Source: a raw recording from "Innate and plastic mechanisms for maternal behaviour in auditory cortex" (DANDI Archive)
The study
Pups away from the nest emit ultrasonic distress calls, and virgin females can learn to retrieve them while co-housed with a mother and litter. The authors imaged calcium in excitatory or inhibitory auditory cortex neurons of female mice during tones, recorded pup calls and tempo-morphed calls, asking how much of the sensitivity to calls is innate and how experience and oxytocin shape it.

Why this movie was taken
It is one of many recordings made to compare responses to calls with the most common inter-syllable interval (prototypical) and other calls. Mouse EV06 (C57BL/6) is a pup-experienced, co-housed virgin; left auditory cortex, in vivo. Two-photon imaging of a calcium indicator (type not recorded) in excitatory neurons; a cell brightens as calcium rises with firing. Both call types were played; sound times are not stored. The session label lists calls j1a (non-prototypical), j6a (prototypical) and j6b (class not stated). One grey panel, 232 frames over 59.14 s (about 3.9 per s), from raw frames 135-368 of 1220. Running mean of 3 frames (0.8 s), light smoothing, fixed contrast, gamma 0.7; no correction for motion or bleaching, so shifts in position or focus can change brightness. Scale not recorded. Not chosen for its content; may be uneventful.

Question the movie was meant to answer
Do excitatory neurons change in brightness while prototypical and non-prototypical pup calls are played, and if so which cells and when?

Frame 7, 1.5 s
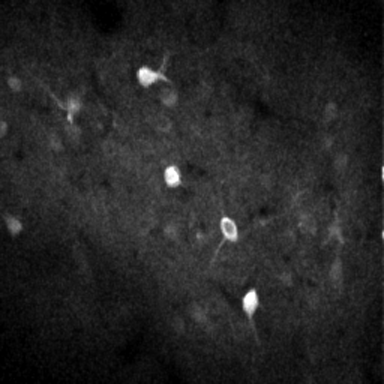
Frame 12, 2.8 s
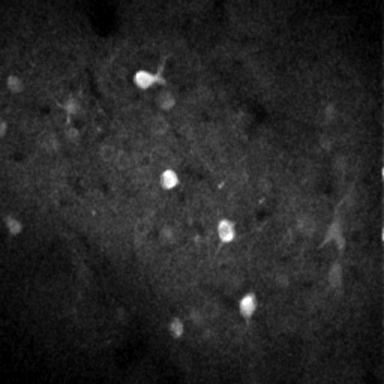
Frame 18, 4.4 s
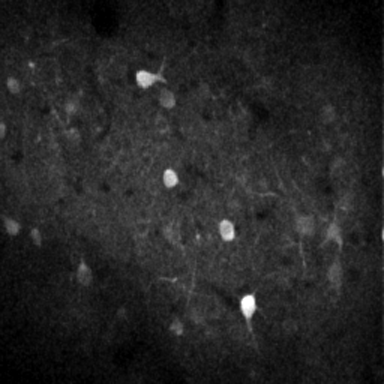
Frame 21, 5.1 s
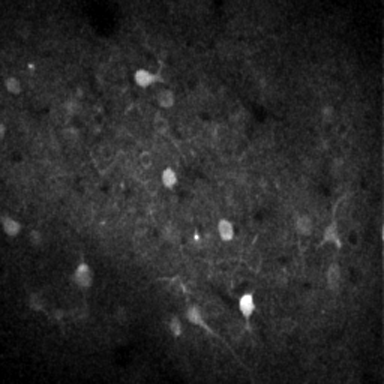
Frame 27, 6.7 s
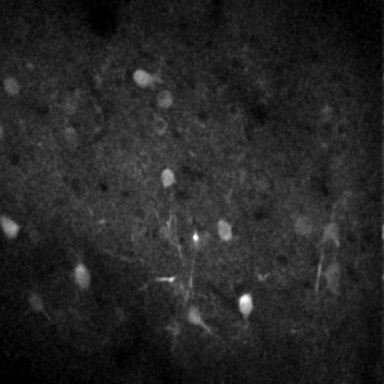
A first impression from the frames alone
Nucleus is dark at burst onset and fills in over the next 1-3 s, in several neurons and bursts. Seen: each of these neurons is a sharp ring around a dark nucleus early in its burst and a more evenly filled soma as the signal falls. The ringed neuron does this twice, and its second sequence (23.0 to 25.3 s) comes with little tissue shift, so refocusing, which the notes invoked for the top neuron, is a weaker explanation there. Established: calcium can enter the nucleus through pores, lags the cytoplasm and clears slowly, and nuclear calcium can influence activity-dependent transcription. Inference: some indicator may be in the nucleus and report a delayed nuclear transient. Blur from cytoplasm above and below the nucleus, fixed-scale clipping, or a small depth change could give the same look.

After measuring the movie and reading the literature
Cell centre brightens later than its rim
In bursts of mouse brain cells the calcium glow often starts as a ring around a dark centre and then evens out; at the same rim brightness the centre was relatively brighter on the way down than on the way up in 70 of 76 bursts, which is most simply a known property of calcium imaging, though its cause was not tested.

Tests that would settle the cause, a nuclear marker, a z monitor, unaveraged raw frames and a nucleus-excluded indicator, could not be run. What follows supports the appearance, less so its mechanism.

During a burst, calcium floods the cytoplasm, and an indicator that is sparse or slow in the nucleus shows this as a ring. The appearance is real: in 7 of 7 examined bursts in 4 neurons of this movie the nucleus/rim ratio begins at 0.40-0.60 and later reaches 0.75-1.18.

'Fills in' is only partly right. The nucleus's half-rise is 0.23-0.4 s late in 5 of 7 bursts; in the other 2 it peaks with the rim, which then fades faster. A longer nuclear half-decay was measured in just 1 of 6 bursts; in one the nucleus did not reach half, and in four it was equal or shorter, with clipped rims blurring that comparison.

Refocusing matters in some of the reader's examples: the top neuron's ratio tracks shift (rho 0.90-0.96) and the middle neuron moves 4.8 px. The reader was right about the ringed neuron's second burst, which moves at most 0.7 px and follows time (0.78), not shift (-0.21); the lowest neuron agrees in the same frames, more weakly (0.45, 0.07).

With fixed masks and matched rim brightness, the centre was relatively brighter on the fall in 70 of 76 bursts over six movies and four mice, and in 43 of 47 with little lateral shift. Left/right and top/bottom rim splits were even (40 and 38 of 76). The size is modest in EV86 (x1.13, 4 of 15 opposite) and NV58 (x1.08). Of 29 bursts with a visible ring, 28 agree, but 23 come from one mouse and repeat the same cells. I dropped 11 bursts after a first run of 80 of 87.

Could processing do it? A running mean acts equally on centre and rim, so it cannot give a scaled copy a lag, but it blends frames during movement (10, 217-219) and blurs timing. Clipping distorts peaks. The single optical plane cannot separate nucleus from cytoplasm above it. The one-minute excerpt limits the number of bursts and cuts some off.

Best explanation: a slower nuclear signal over blurred cytoplasm, about 75% for the ringed bursts counted; axial motion or slower out-of-plane cytoplasm are live rivals. Transcriptional meaning is untested. The source paper could not be opened. Nearest opened paper, PMC9699699, already describes nuclear GCaMP and slow transients in cortex in vivo; PMC1950097 found no measurable delay in culture. Only this dataset's within-burst count is new. Useful mainly as a caution for whole-soma traces (inference).

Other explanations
1. Refocusing. For: several named bursts coincide with 1.5-4.8 px shifts; top-neuron ratio tracks shift at rho 0.90-0.96; change correlates with shift over all bursts (rho 0.29, p=0.011). Against: 43 of 47 still bursts; ringed burst 2 and lowest neuron at most 0.7 px. Lateral stillness does not prove axial stillness. Sole cause about 10%; contributor in some bursts likely.
2. Cytoplasm above and below the nucleus is slower than the in-plane rim, with no nuclear indicator. For: rim halves differ slightly in time in 3 of 6 bursts. Not excluded; about 12%.
3. Clipping, gamma. For: rims clip at peak, up to 90% in one burst, so peak ratios and lags are unreliable. Against: gamma inverted; rise frames with over 2% clipped pixels excluded (the fall frame was matched in rim level, not checked separately); top burst 1 is at most 10% clipped. Sole cause about 2%.
4. Constant blur. For: can set the early ratio. Against: predicts a scaled copy, which fits worse in 6 of 6 bursts. Sole cause about 1%.

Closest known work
Nearest opened: PMC9699699 (GCaMP-X, eLife 2022; passages). Same: in vivo two-photon imaging of cortical neurons with GCaMP in the nucleus (N/C ratio above 0.8 = nucleus-filled), aberrantly wider transients and slower on/off rates in GCaMP neurons. Differs: compares cells and indicators, not centre with rim inside one burst, in the passages read.
PMC1950097 (Eder and Bading 2007; passages opened). Same: somatic calcium spreads into neuronal nuclei. Differs: cultured hippocampal neurons, uncaging, and no measurable delay across the envelope, which speaks against a barrier-made lag.
PMC9795003 (opening of abstract only): delayed rises and low resting nuclear calcium in culture with Fura-2.
PMC6664352 (opened): nothing on the cell nucleus. PMC2262942 (opened): no match. PMC8387235 (opened): GCaMP6s photometry, does not identify this indicator. Three ids tried for Chen 2013, Tian 2009, Zariwala 2012 were unavailable.
Left as new: only the within-burst count in this dataset.

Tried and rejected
Onset-derived masks were replaced by fixed-geometry masks. The first fixed-mask run gave 80 of 87 bursts; I then dropped four poorly outlined soma entries (11 bursts: 10 up, 1 down) after seeing results, leaving 70 of 76. Cells were chosen by eye from bright somata, so quiet or dim cells are under-sampled. No time constant is claimed because fits gave 0.4-20 s. Two scripts failed.

